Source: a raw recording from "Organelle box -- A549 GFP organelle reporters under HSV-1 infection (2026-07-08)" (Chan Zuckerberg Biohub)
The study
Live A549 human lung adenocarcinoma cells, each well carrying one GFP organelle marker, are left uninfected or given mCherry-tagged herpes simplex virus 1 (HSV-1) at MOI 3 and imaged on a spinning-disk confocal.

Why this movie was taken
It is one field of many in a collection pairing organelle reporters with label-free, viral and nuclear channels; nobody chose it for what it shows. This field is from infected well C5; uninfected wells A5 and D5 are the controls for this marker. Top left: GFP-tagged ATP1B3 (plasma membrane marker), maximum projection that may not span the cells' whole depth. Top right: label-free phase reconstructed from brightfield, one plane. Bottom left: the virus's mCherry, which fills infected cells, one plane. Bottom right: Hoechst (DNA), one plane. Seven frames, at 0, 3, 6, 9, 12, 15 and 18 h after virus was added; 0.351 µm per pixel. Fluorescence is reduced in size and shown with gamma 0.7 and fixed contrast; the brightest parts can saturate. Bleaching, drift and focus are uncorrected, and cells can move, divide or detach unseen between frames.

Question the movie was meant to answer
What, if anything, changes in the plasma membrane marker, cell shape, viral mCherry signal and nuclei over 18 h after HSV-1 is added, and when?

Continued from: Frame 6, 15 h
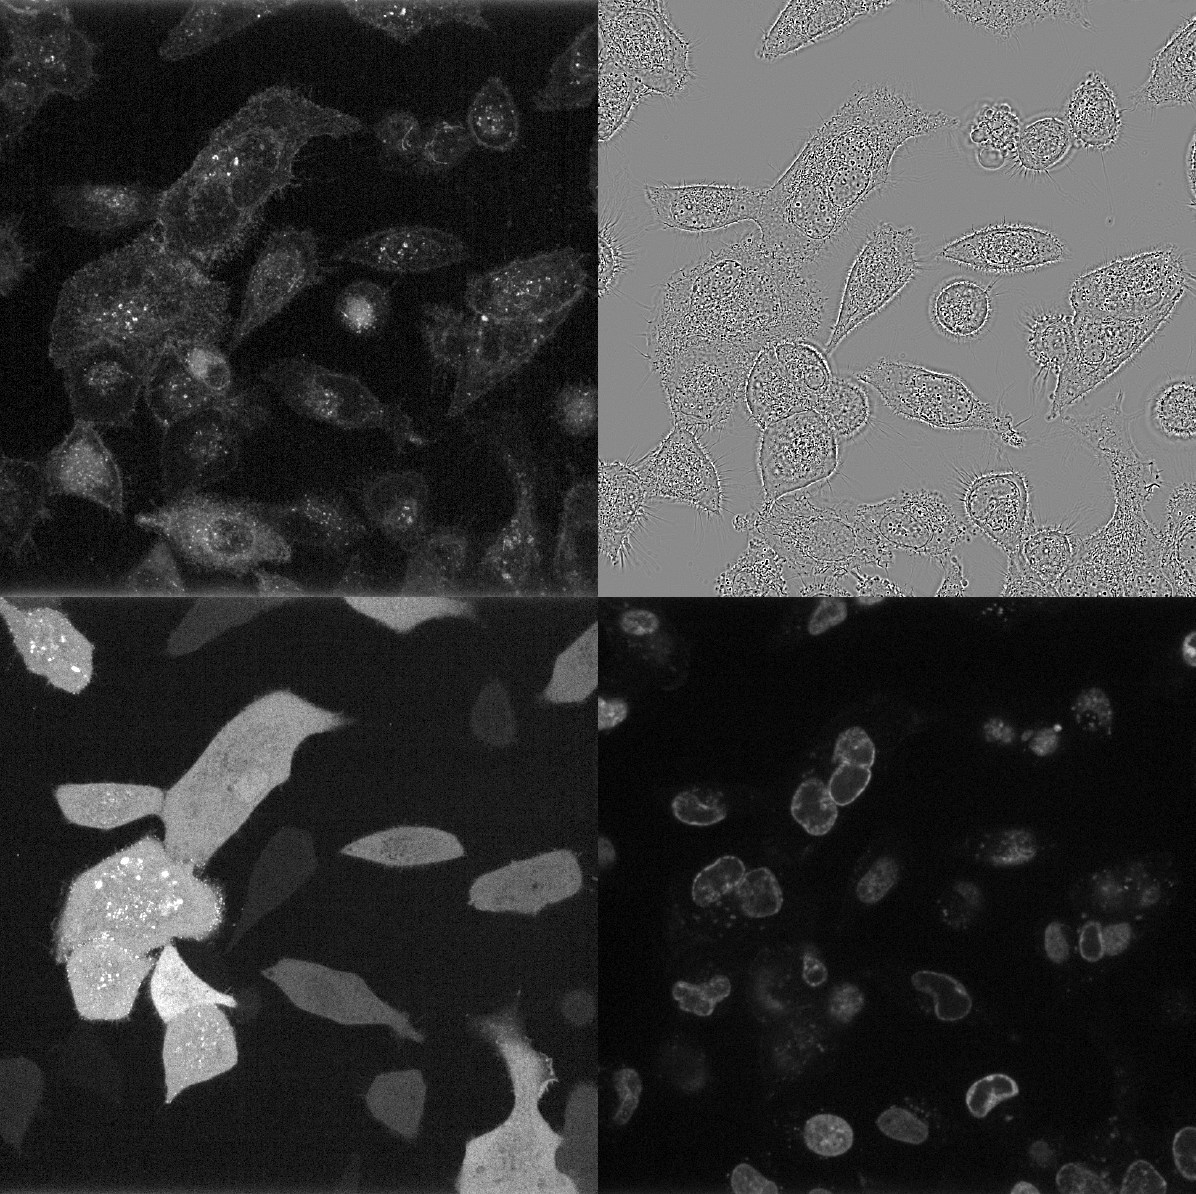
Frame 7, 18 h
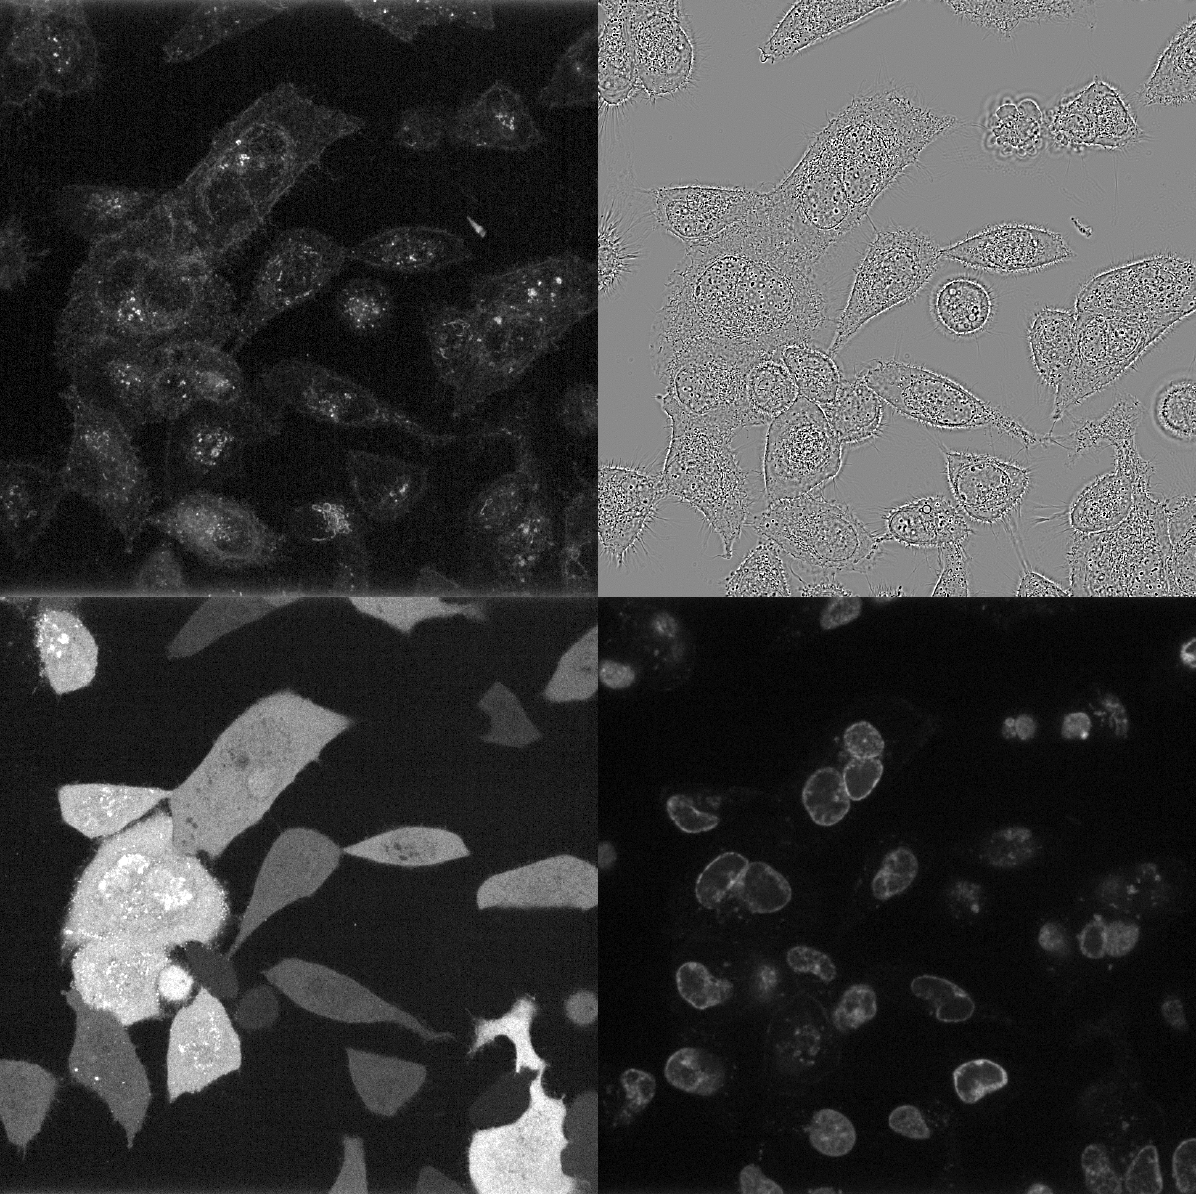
Infection is now field-wide but still staggered: about 26 cells show mCherry. The earliest cells, including the large multinucleate one, have levelled off, as has a spindle cell in the centre, while later starters overtake them. mCherry climbs in the tapered cell, whose nucleus now has a chromatin rim, and in a lower-left cell that has spread out, so detectable expression doesn't oblige a cell to round up.

In the punctate pair's upper cell, the two nuclei have swollen further, and mCherry gathers in patches over both, perhaps viral assemblies or perinuclear endolysosomes; one plane cannot separate them. A sharp mCherry step against the large cell argues against cytoplasmic mixing there. The pair's own seam is harder to see, but a shallow trough and different levels on either side remain, so fusion is not supported.

The brightest wedge-shaped cell has probably contracted into the small sphere. The lobulated mCherry-negative cell now overlies condensed, apparently fragmented DNA, consistent with apoptosis.

ATP1B3 fades further at many borders while perinuclear puncta persist or brighten. A spread mCherry-negative cell near the bottom has kept about 90% of its ATP1B3 since 9 h, whereas three bright infected cells have lost 50–80%. With uninfected fields keeping most of theirs, this points to infection-linked internalisation, degradation or reduced delivery, not bleaching. The link is not exclusive, however: a second mCherry-negative cell now packs ATP1B3 into a tangle of looped tubules, perhaps infection still below detection or a stressed cell.

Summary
A549 cells renew their surface Na⁺/K⁺-ATPase through secretion and endocytosis; HSV-1 takes over the nucleus for replication, then the membrane traffic for assembly. At 0–3 h the cells behaved as a motile epithelium, with ATP1B3 at contacts, ruffles and internal pools and no detectable mCherry. By 6 h viral expression was faintly detectable in three cells; in two, chromatin already lay at the nuclear rim, probably displaced by replication compartments. Many cells, mostly mCherry-negative, had retracted, leaving fibres, while uninfected fields kept spreading. Expression reached about ten cells by 9 h, fifteen by 12 h, just over twenty by 15 h and 26 by 18 h, through staggered onset, secondary spread or both. From 12 h early infected nuclei were hollow and some enlarged; mCherry puncta, first seen in two cells at 9 h, accumulated in several. ATP1B3 faded at borders while internal puncta persisted or brightened. Shape responses varied: some infected cells rounded, while others stayed spread or elongated. One mCherry-negative cell became lobulated and its DNA fragmented, suggesting apoptosis.

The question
The movie, with wells A5 and D5, answers most of this. Viral expression is absent at 0–3 h, faint at 6 h, strong but uneven from 9 h, and widespread by 18 h. Nuclear remodelling tracks infection from 6 h and is most obvious at 12–18 h; one infected cell's two nuclei grew in section from about 370 to 580 µm² between 9 and 18 h. Cells retract by 6 h: cover falls from 79% to 68%, then to about 62% at 12 h, whereas four uninfected fields, starting at 61–91%, rise to 93–100% and show no such sustained retraction. Retraction thus goes with the infected wells, although mCherry-negative cells share it. Mean ATP1B3 signal over the detectable cell area falls by about 70%, against 18–41% in uninfected fields, and small bright puncta per cell area rise about threefold with no increase in those controls. Bleaching therefore explains only part of the loss. The shift toward internal puncta starts by 12 h and is clearest at 15–18 h. Internalisation, degradation and reduced delivery are not separated here; in keratinocytes, HSV-1 does remodel the cell surface (PMC7539533).

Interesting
1. ATP1B3 puncta lie near small mCherry-free spots in the large cell, on average 1–2 µm away where random placement gives about 3.5 µm (15–18 h). The spindle cell beside the central gap looks similar but has too few spots to test. Infection may enlarge endosomes or Golgi-derived vesicles that hold the pump and exclude cytosolic reporter. Confidence is low to moderate, because a projection is compared with one plane. Matched z-stacks, EEA1, LAMP1 and TGN46 staining, and surface ATP1B3 uptake would test it.

2. The three cells that lit first (6 h) levelled off by 15–18 h at or below about half the signal of the brightest later starters. Dilution in the large multinucleate cell could explain one of them, but a small spindle cell also plateaued, so onset and final output may be set separately. Two of the three touch the field edge, so confidence is low. Relate onset and plateau to cell area, nuclear number and incoming genome counts across fields.

3. Two mCherry-negative cells diverged. A spread one near the bottom kept textured chromatin and about 90% of its ATP1B3 from 9 to 18 h; a rounded one in the central gap lost most of its diffuse ATP1B3 and became vacuolated. The first may have escaped entry or silenced the genome; the second may be damaged or infected below detection. Their negativity is fairly certain, its cause unknown. ICP4 staining with viral-DNA FISH and a viability dye would distinguish these.

